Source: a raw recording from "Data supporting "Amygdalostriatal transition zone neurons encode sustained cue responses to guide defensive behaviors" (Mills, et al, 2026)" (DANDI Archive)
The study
The amygdalostriatal transition zone (ASt) lies between the amygdala and the tail of the striatum. The authors recorded its neurons in freely moving mice during reward- and shock-tone tasks or contextual fear conditioning, to ask how they represent threat and reward cues and how this relates to defensive behaviour.

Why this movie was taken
It records male Drd1a-Cre mouse K008 on day 4 of contextual fear conditioning, in the unconditioned control context (context B). A head-mounted one-photon Miniscope images a calcium indicator (not named) in Drd1a-expressing ASt neurons; it brightens when a neuron is active. Left: fluorescence, mostly out-of-focus glow. Right: local change from each pixel's baseline (30th percentile in this clip), smoothed over 3 frames, diffuse background subtracted; active cells are bright spots, and paired light and dark edges are residual motion. The clip lasts 59.57 s (178 frames, about 0.34 s apart, each averaging 5 raw frames), starting 459 s into the recording. No stimuli are logged and no behaviour is given. The movie is motion-corrected by the authors, with fixed contrast; bleaching is uncorrected, spatial scale unknown.

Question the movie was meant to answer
Which cells, if any, change in calcium signal while the mouse is in the control context, when, and for how long?

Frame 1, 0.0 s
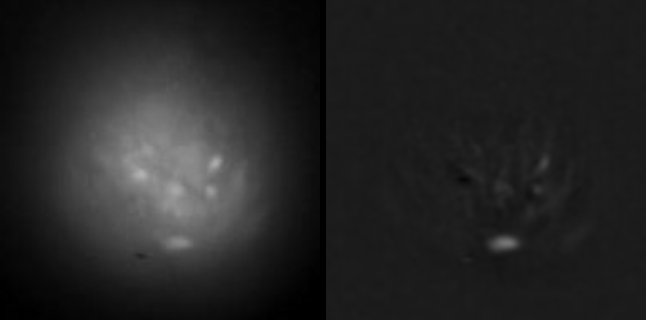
The neurons filmed here are Drd1a-expressing cells of the amygdalostriatal transition zone, probably mostly GABAergic projection neurons resembling the medium spiny neurons of the striatum. In striatum, such cells rest at a very negative potential, so they stay quiet until converging cortical, thalamic or amygdalar inputs drive them to fire; dopamine acting on D1 receptors raises their excitability. Spiking opens voltage-gated calcium channels, and the indicator reports the resulting calcium rise, which outlasts the spikes themselves. The recording asks which of these cells become active, and for how long, while a fear-conditioned mouse occupies a context never paired with shock.

At this moment activity is sparse: one neuron near the margin of the lit tissue holds calcium clearly above its own baseline, so it was probably already firing before the clip began. Several other cells glow in the raw fluorescence but barely rise in the change signal, so their brightness mostly reflects resting calcium, indicator level or depth rather than a current event. Two of them, neighbours on one flank, show a faint excess, but adjoining dark edges mean residual motion could explain it. Without behavioural data, the active cell cannot be tied to freezing, movement or safety.

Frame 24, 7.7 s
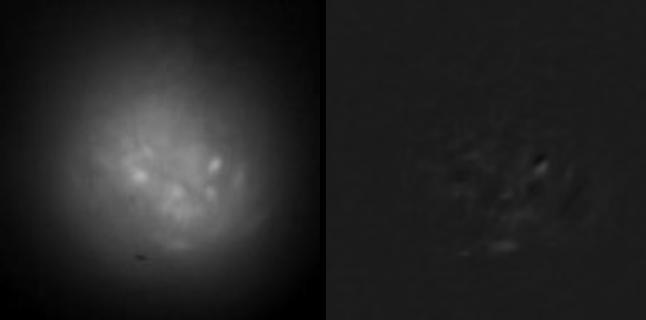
The marginal neuron is coming down from the calcium event that was already under way when the clip opened. Its signal falls smoothly, with no fresh rise, to roughly half within the first few seconds and then more slowly, leaving only a faint excess by 7.7 s. The likely explanation is that its spiking stopped or thinned out while pumps and exchangers cleared calcium from the cytosol and the indicator released what it had bound. A decline this long may reflect a strong burst, some continued sparse firing or a slow indicator; the movie cannot separate these. Bleaching or a general loss of focus is unlikely, because other cells keep most of their brightness.

Of the two flank neighbours, the upper one now pairs light with dark, which favours motion over activity. The lower one loses its faint excess and dims in the raw fluorescence, so a small decaying event there remains possible. No other cell shows a convincing new transient.

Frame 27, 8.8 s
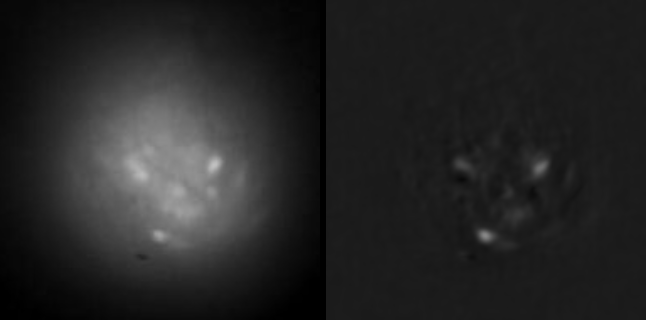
A second neuron, beside the fading marginal cell, begins a calcium event of its own. It is barely detectable at 8.1 s, clear at 8.4 s and brighter still at 8.8 s, while its neighbour stays faintly raised, so this is not the earlier event rekindling. A sub-second rise against the neighbour's slow decline fits a spike burst opening calcium channels faster than the cell can clear the calcium.

Two other cells join it within the same third of a second. The upper flank neighbour brightens in both views with little dark edge, and its raw fluorescence jumps far more than in the other flank cell, so it is probably firing rather than moving. On the opposite flank, a compact patch next to a steadily bright cell appears at 8.4 s and weakens slightly by 8.8 s; it survives when the small tissue shift is allowed for while the bright cell itself hardly changes, so it is probably a third neuron.

Other cells hold steady, arguing against a global brightness change. Onsets this close together could reflect shared input. The tissue shifts by much less than a cell width at the same moment, so movement may accompany the event, but it is too small to create it.

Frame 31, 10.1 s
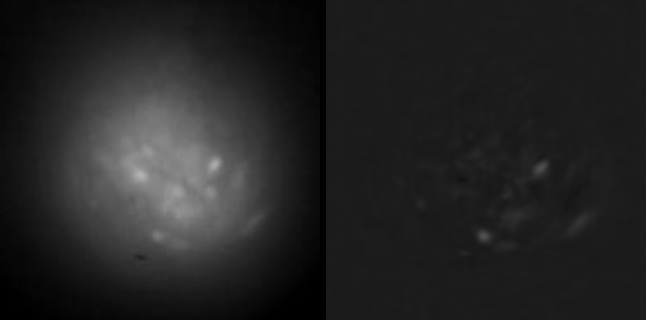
The brief cluster of activity is ending while another cell, on the margin toward the flank pair, begins a calcium event. Its signal is at most a hint at 9.4 s, faint at 9.8 s and clear in both views by 10.1 s, without a strong dark partner, so new firing is more likely than motion. Its stretched outline may be lens-edge distortion, since lenses of this kind blur and distort cells toward the side of the field (PMC12048154), or an obliquely viewed neurite.

The second neuron peaked near 8.8 s and has lost more than half its signal, much faster than the first marginal cell's long decline. It probably fired a short burst, then cleared the calcium without sustained input. The upper flank neighbour fades nearly as fast but stays raised. The small neuron on the opposite flank loses its signal smoothly, by about half each second, while the cell beside it stays bright; that decay suits a brief event better than a passing shift.

Three cells therefore started together and a fourth followed more than a second later, so one input may have driven the first three, but it did not drive all four at once.

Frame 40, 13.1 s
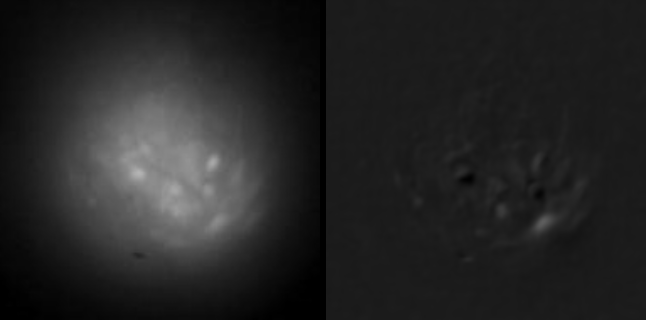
Another neuron, between the lower flank neighbour and the margin, begins a strong calcium event as the earlier activity dies away. It is absent at 12.1 s, clear in both views at 12.8 s and brighter at 13.1 s, so it has probably just fired a burst and its calcium is still rising.

Before this, the stretched marginal cell and the cells beside the first event fade steadily, consistent with calcium clearance after firing slowed. Two small spots on the far opposite flank rise by 10.8 s and are fading by 12.1 s, probably a brief, weak event.

The tissue shifts slightly between 12.1 and 13.1 s, darkening the edges of steady cells, so the lower flank neighbour's apparent drop is not inhibition and a faint new spot in the central cluster is uncertain. The shift is too small to carry the stretched cell to the new site, although a focus change could contribute. In striatum, D1 neurons often fire around movement, but one coincidence cannot establish that here.

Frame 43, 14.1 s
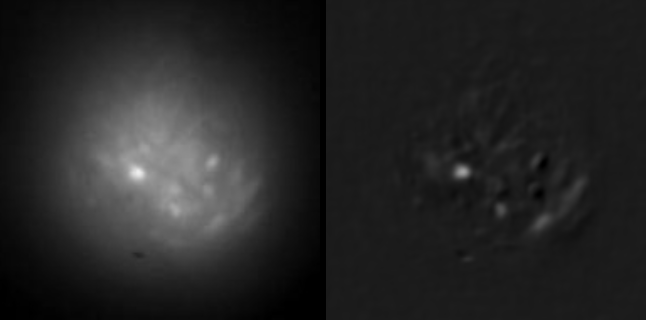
The steadily bright neuron on the flank opposite the pair now begins its own calcium event. A dark motion edge still cuts into it at 13.5 s, but by 13.8 s the whole cell body rises above baseline, and at 14.1 s it is the strongest signal in the field and still climbing. It also brightens in the raw fluorescence, so a spike burst adding calcium to its high resting glow fits better than displacement. A diffuse patch just outside it rises at 13.8 s and is already fading, perhaps a deeper cell.

The central-cluster spot I called uncertain now looks like a real event: it strengthens by 13.5 s and eases by 14.1 s. The neuron that led at 13.1 s is already declining, probably as its firing slows and calcium is cleared. Outside the flank pair a separate elongated cell, lying between the stretched marginal cell's site and the upper neighbour, has been rising slowly since about 13 s; both it and the 13.1 s cell are visible together, so this is not a second bout in the stretched marginal cell.

Four or five cells have thus begun within about a second and a half, just as the tissue starts to drift. Separate inputs, or one drive reaching cells with different thresholds, would both fit.

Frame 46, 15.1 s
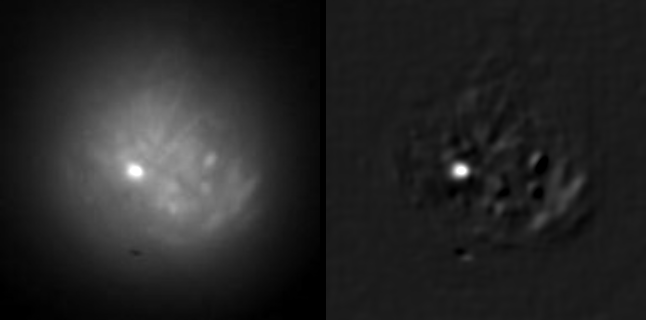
The neuron on the flank opposite the pair keeps loading calcium, and its event is now the largest of the clip so far. Its cell body brightens in both views at every step from 14.1 to 15.1 s, so the rise has lasted over a second. That is longer than the near-immediate onset of the second neuron and suggests continued spiking, with calcium entering faster than pumps and exchangers remove it. The soma now reaches the display limit, so its peak cannot be judged. Thin processes fan out from it toward the middle of the field and brighten with it. They converge on this soma and on no other, so they are probably its dendrites; in slices, spikes travel back into the dendrites of striatal projection neurons and raise calcium there (PMC6481990).

Its activity is not shared: the central-cluster cell fades to a weak remnant, and the neuron that led at 13.1 s eases further, both consistent with clearance after firing slowed. The whole tissue is drifting by roughly a third of a cell body, deepening the dark edges on the flank pair, which are therefore not evidence of inhibition. The elongated cell outside the pair keeps climbing smoothly even when the drift is allowed for, so a slow event in it is likely.

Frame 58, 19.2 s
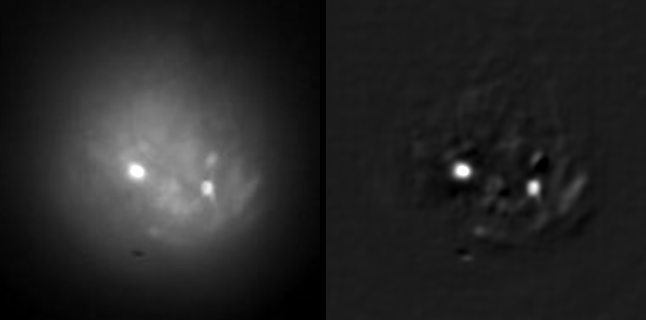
The lower neuron of the flank pair fires up abruptly while the neuron on the opposite flank remains heavily loaded with calcium. The lower flank cell is only slightly raised at 18.5 s, but by 19.2 s its whole body is bright in both views and has overwhelmed its dark motion edge, so a strong spike burst is far more likely than displacement. Thin extensions leave the soma as it brightens and are probably dendrites sharing the calcium rise.

The opposite-flank neuron has now been raised for over five seconds. Its fan of dendrites stays bright until about 16.5 s, then loses half its signal in little over a second, while the soma remains saturated. Its firing was therefore probably dense for about three seconds and has since thinned, and the long somatic signal is largely calcium still to be cleared.

Between these, the neuron that fired at 8.8 s beside the first marginal cell fires again: allowing for the drift it occupies the same site, jumps at 16.8 s and is mostly gone by 19.2 s, a brief burst. The elongated cell outside the flank pair peaks near 16.5 s and then fades slowly as the drift eases.

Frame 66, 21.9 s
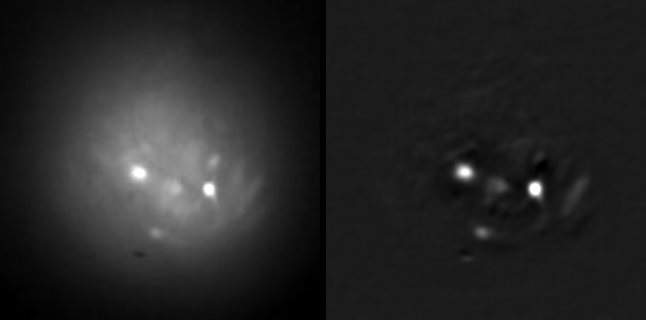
The lower flank neuron keeps loading calcium and overtakes the opposite-flank neuron, whose event is winding down. The lower flank cell climbs until about 20.5 s, then stays near the display limit through 21.9 s. Fine processes leading away from its soma are brightest near 20 s and have almost faded by 21.5 s while the soma stays bright. They converge on this cell and run a different course from the opposite-flank neuron's fan, so they are probably its dendrites. Thin dendrites, with their large surface for their volume, should clear calcium sooner than the soma, so dense firing probably ended about when they dimmed and the somatic plateau is mostly slow clearance. The opposite-flank neuron's bright core shrinks gradually, its own dendrites already dark.

The margin cell below the central cluster, the one active around 17 s, rises again from 20.9 s, peaks near 21.2 s and eases, consistent with another brief burst. A diffuse central-cluster signal jumps up at 19.9 s and then fades slowly, perhaps a deeper, weakly active cell.

Motion edges soften, and the elongated cell outside the pair fades.

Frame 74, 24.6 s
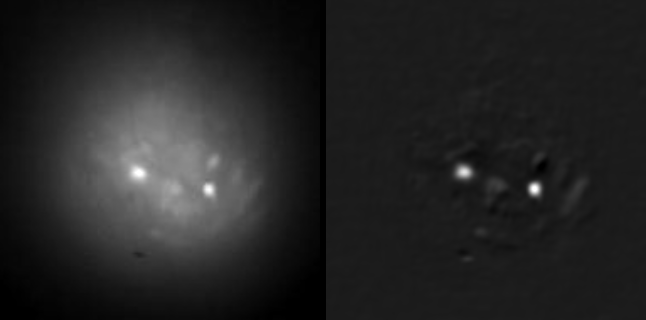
The active neurons are all winding down together, and no new calcium event begins. The margin cell below the central cluster clears fastest: its signal roughly halves in just over a second and is only a trace by 24.6 s, which fits a brief burst followed by extrusion and buffering of calcium.

The lower flank neuron starts to come off its plateau, its saturated core shrinking steadily from about 22.9 s. The opposite-flank neuron, raised for more than ten seconds, declines more gently. Since the margin cell drops so much faster, a slow indicator alone is unlikely to explain these long tails. The fine dendrites of both cells are already dark, so a heavier calcium load or slower clearance in the soma is more likely than continued dense firing; sparse residual spikes could still contribute, and the display limit hides part of each decline.

The lower flank cell's short stub fades with the soma and may be its proximal dendrite. The diffuse central signal weakens only slightly. The dark edge beside the upper flank neighbour persists, so its activity remains unreadable.

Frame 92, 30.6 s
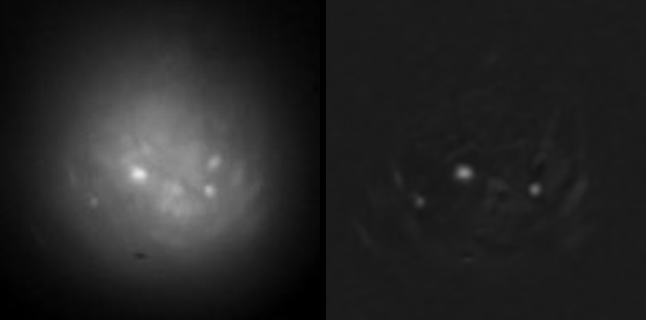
The network stays quiet for about five seconds before a neuron on the outer margin, beyond the opposite-flank neuron, begins a calcium event. It is a bare hint at 29.6 s and a compact spot in both views by 30.6 s, so a spike burst is likely. It occupies the same site as the brighter of the two small spots that rose near 10.8 s, and the fainter one rises with it again, so this is probably a second event in the same cell or pair. Other faint curved streaks appear around the margin at the same moment, and I would not count these as active processes.

Meanwhile both large events decay smoothly without rekindling, as expected if calcium clearance outpaces any remaining spiking. The lower flank neuron falls with a half-time of about three seconds and has dropped below the opposite-flank neuron, which takes some seven or eight seconds to halve and is still raised over 16 s after its onset. With no new rise and no bright dendrites, slower clearance or a heavier load explains that tail better than persistent firing.

As drift eases, the upper flank neighbour's dark edge largely vanishes and the cell sits near baseline, confirming that the edge was motion, not inhibition.

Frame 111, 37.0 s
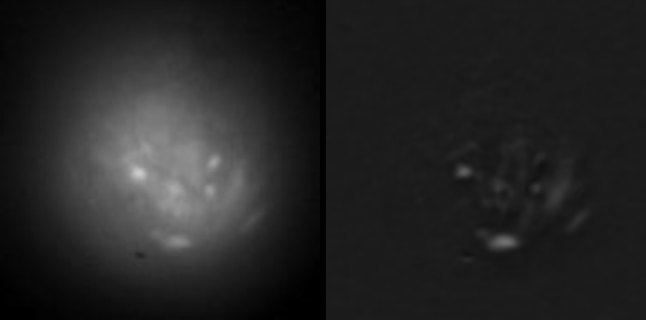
Activity now shifts to two adjacent neurons on the margin below the central cluster, which fire one after the other. The first is absent at 32.6 s, bright in both views at 33.7 s and nearly gone by 37.0 s, so it probably fired a short burst and then cleared its calcium. Its broader neighbour appears by 36.0 s and is still brightening at 36.7 s, near its peak at 37.0 s. Both are visible together at 36.0 s, so these are two cells rather than one displaced. By position they are cells already met: the first fired at 8.8, 17 and 21 s, and the broader one is the marginal neuron that was decaying when the clip opened. The order is reversed from the start of the clip, which argues against one simply driving the other.

Outside the flank pair, the stretched marginal cell of 10.1 s brightens again by 35.0 s, and a broader band nearer the pair strengthens from 36.0 s. Both show in the raw fluorescence and are separately placed, so both are probably distorted edge cells firing, the band less certainly because the tissue shifts a little.

The outer-margin spot fades smoothly, supporting a real event. The lower flank neuron falls to a trace, while the opposite-flank neuron keeps its slow tail, over 20 s after onset.

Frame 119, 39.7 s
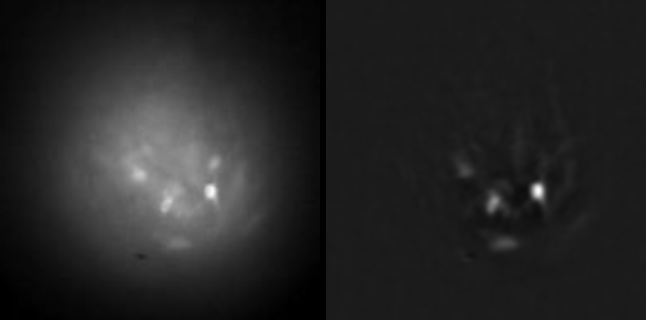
The lower flank neuron fires again, about twenty seconds after its first large event began. It is only a trace at 38.7 s, bright in both views by 39.4 s and stronger still at 39.7 s, so a dense spike burst has probably reloaded a cell that had nearly cleared its calcium. A short stub and a fine process leading away from the soma reappear along the course seen near 20 s, which supports dendrites of this cell filling with calcium again.

About a second earlier, an elongated neuron in the central cluster begins its own event: faint at 38.0 s, near its peak at 38.7 s and easing by 39.7 s, consistent with a shorter burst. The upper flank neighbour shows a small brief rise with it at 38.4 s. The dark surround near the central cell and the lower flank neuron is probably left by background subtraction and does not show inhibition.

The broad margin neuron stops rising by about 37.4 s and decays as clearance takes over, at much the same pace as when the clip opened. The oblique bands and the opposite-flank neuron's tail also fade, so the new events are cell-specific, not a general brightening.

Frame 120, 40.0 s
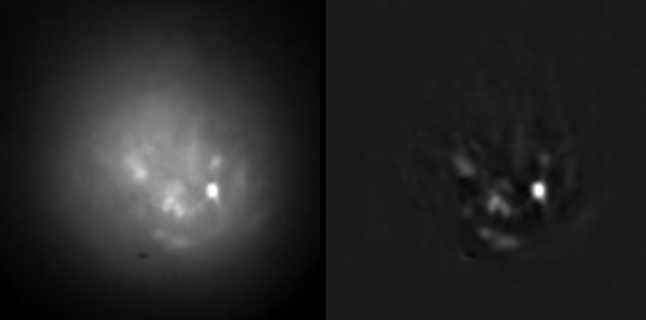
Several neurons now raise their calcium within about a third of a second, joining the lower flank neuron, which is still loading calcium and saturates the display in both views. The clearest newcomer lies beside the elongated central-cluster cell, on the side toward the flank pair. It was no more than diffuse glow at 39.7 s and is now a distinct body, while the elongated cell remains visible and slightly dimmer, so this is a second neuron. Its place matches the central spot that fired at 13.5 s.

Below them, the smaller margin cell next to the broad margin neuron begins to rise again, and a small spot appears between it and the opposite flank. The opposite-flank signal extends outward while its original soma does not brighten. The extension sits where the small neighbouring cell fired at 8.4 s and stays when the tissue shift is allowed for, so it is probably that neighbour firing again.

Near-synchrony hints at a shared input, unlike most of the earlier onsets. The tissue shifts by a small fraction of a cell at the same moment, and the upper flank neighbour's faint excess has no counterpart yet in the raw fluorescence, so that one is not counted.

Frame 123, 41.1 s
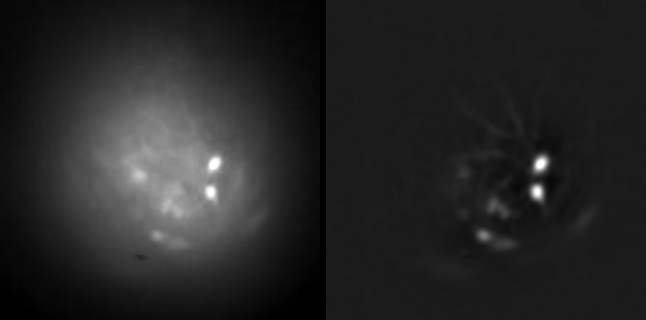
The upper flank neuron launches much its strongest calcium event so far, over a second after its lower neighbour reloaded. Its raw fluorescence is flat at 40.0 s, jumps at 40.4 s and reaches the display limit by 41.1 s, so a dense burst is likely. The lower neuron stays saturated but its bright core shrinks slightly, so the pair overlap without rising together; the lag fits staggered recruitment, but does not show that one drives the other.

Thin processes brighten with the upper soma and converge on it, reaching several soma diameters toward the middle of the field. They follow a different course from the lower neuron's and the opposite-flank neuron's processes, and they stayed dark during the much larger drift of 13–18 s, so they are most likely this cell's dendrites filling with calcium. In slices, spikes in striatal projection neurons spread back into the dendrites in this way (PMC6481990).

The smaller margin cell persists, strengthening to about 40.7 s and then easing, which confirms a separate event. The two central-cluster cells remain distinct as they fade together, consistent with short bursts and clearance. The opposite-flank neighbour loses most of its signal within a second, a smooth decay like that of its event at 8.4 s.

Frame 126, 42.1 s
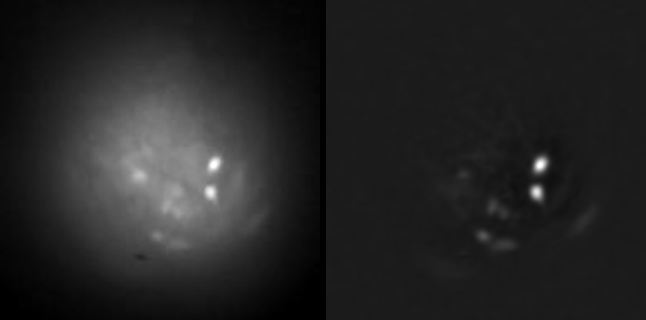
The burst of recruitment is over and every strongly active cell has turned toward recovery, with no convincing new calcium event. The upper flank neuron stops climbing by about 41.4 s and its saturated core then shrinks slightly, so its firing has probably slowed after a rise of under a second. Its lower neighbour, which reloaded earlier, is further along: its core dims at each step and is barely saturated by 42.1 s. Their order of decline follows their order of onset, as expected if each cell fired its own burst and then cleared the calcium.

The upper neuron's dendrites peak at 41.1 s, halve within about 0.6 s and keep less than a third of their signal at 42.1 s, while the soma has barely dimmed. Thin processes have more membrane for their volume and so should clear calcium sooner; their fall suggests that dense firing lasted about a second and that the bright soma now mostly reports clearance.

The smaller margin cell loses about half its signal within little more than a second, while its broad partner fades more gently, so the two clear independently. The central-cluster pair also keeps dimming. The stretched marginal cell beyond the pair is weakly raised, but too faint in the raw fluorescence to call a third event.

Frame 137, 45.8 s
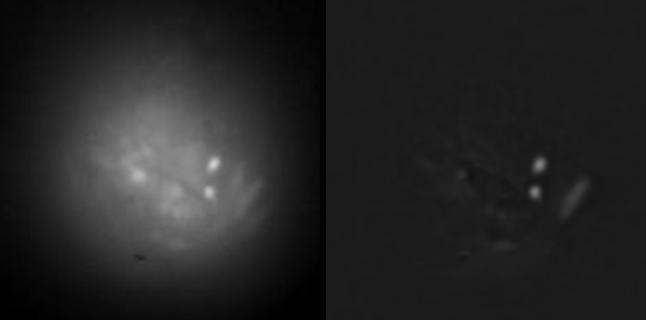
The elongated cell outside the flank pair that rose between 13 and 17 s begins a second calcium event while the recently active neurons keep recovering. It is faint at 43.4 s, climbs to about 44.4–45.1 s and eases only slightly by 45.8 s in both views, so it probably fired for a second or so. It again rises over more than a second and is slow to decline, more sluggish than the margin cells in both its events. At onset it sits beside the fading stretched marginal cell, and both are visible together, so these are two sources. It has no strong dark partner, which makes firing likelier than motion; its stretched shape may be a soma distorted at the lens edge.

The flank neurons dim smoothly without rekindling, the lower one remaining ahead, as expected when clearance outpaces calcium entry. Their fine dendrites are dark, and the lower cell's stub goes too. The central pair and smaller margin cell are almost cleared by 45.1 s, while the broad margin neuron keeps a slower tail. A dark edge appearing beside the opposite-flank neuron marks a slight tissue shift, not inhibition.

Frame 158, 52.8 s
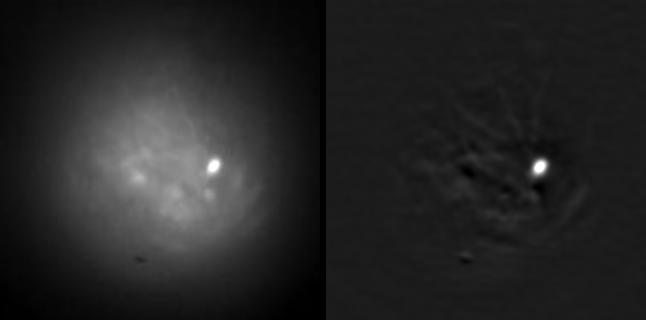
The upper flank neuron fires again, about twelve seconds after its first strong event, and this time without its lower neighbour. Both cells had been clearing calcium since 45.8 s, the upper to a weak excess and the lower to a trace by 51.8 s. A second later the upper soma saturates both views, so a dense spike burst has probably reloaded it. The lower cell's raw fluorescence does not rise, so the pair need not be recruited together.

About six thin processes light up at once and radiate from the upper soma toward the middle of the field. They retrace the pattern seen when the same cell fired at 41 s, although the tissue is now displaced the other way, so they are this neuron's dendrites rather than motion. A radiating arbor like this suits a medium spiny neuron, whose spikes are known to spread back along its dendrites (PMC6481990). Only the part nearer the lens centre shows, probably because the lens blurs processes toward its edge (PMC12048154).

The tissue shifts at the same moment, as it did near 40 s, so movement-related drive is possible but unproven. The elongated cell declines slowly over several seconds. A diffuse patch beyond the opposite-flank neuron rises at 49.5 s and fades within about two seconds, perhaps a weak event in an out-of-focus cell.

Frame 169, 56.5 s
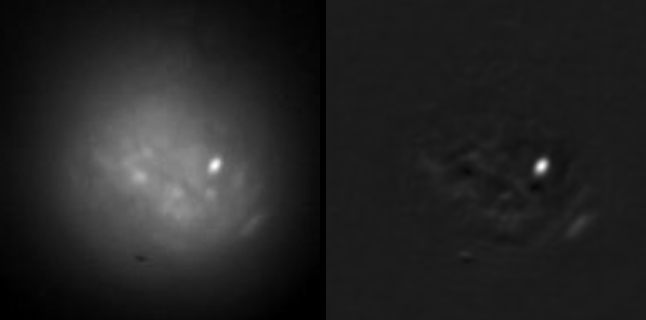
The upper flank neuron finishes loading calcium and starts to clear it while its lower neighbour remains without a matching event. Its saturated soma is slightly larger at 53.5 s, then its bright core contracts steadily to 56.5 s. Its dendrites are brightest at 52.8–53.2 s, fall by more than half by 53.8 s and are almost gone by about 54.5 s, while the soma stays bright. The burst therefore probably lasted about a second, and the thin dendrites emptied of calcium well before the larger cell body, as they did after the event at 41 s.

The stretched marginal cell outside the flank pair then fires again: it is faint at 55.9 s and distinct in both views at 56.5 s. It lies beside the fading elongated cell, both being visible at 55.9 s, so displacement is unlikely, and it occupies the same site as the events at 10.1 and 35.0 s.

A diffuse patch beyond the opposite-flank neuron, close to the one at 49.5 s, rises around 55.2 s and weakens within about a second, perhaps a weak event in a deeper cell, though residual motion could explain it.

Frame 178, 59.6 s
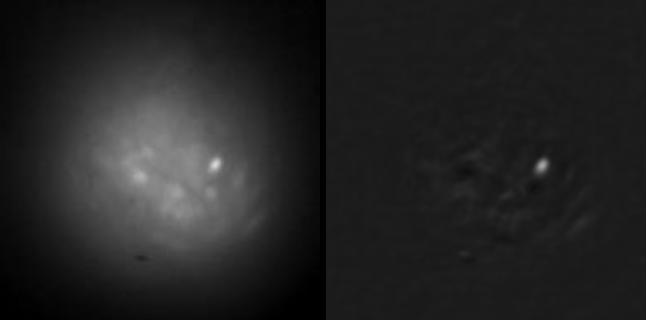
The last two active neurons are clearing calcium as the clip ends, and no new event begins. The elongated margin cell rises no further after about 57.2 s and is a faint trace by 59.6 s, consistent with a short burst. The upper flank neuron drops out of saturation and dims smoothly, but stays well above baseline in both views. It started with a larger signal, so its longer tail may reflect a heavier calcium load, with or without residual spiking. The clip ends before its full duration can be measured.

The dark patch at its lower neighbour lightens as the upper soma dims, so background subtraction may contribute alongside the motion I suggested; it still does not show inhibition.

Over the minute, these Drd1a neurons were active sparsely and mostly in staggered fashion, with events lasting from a couple of seconds to over twenty and both flank neurons firing repeatedly. Without behaviour or a conditioned-context comparison, this cannot be linked to safety or fear.

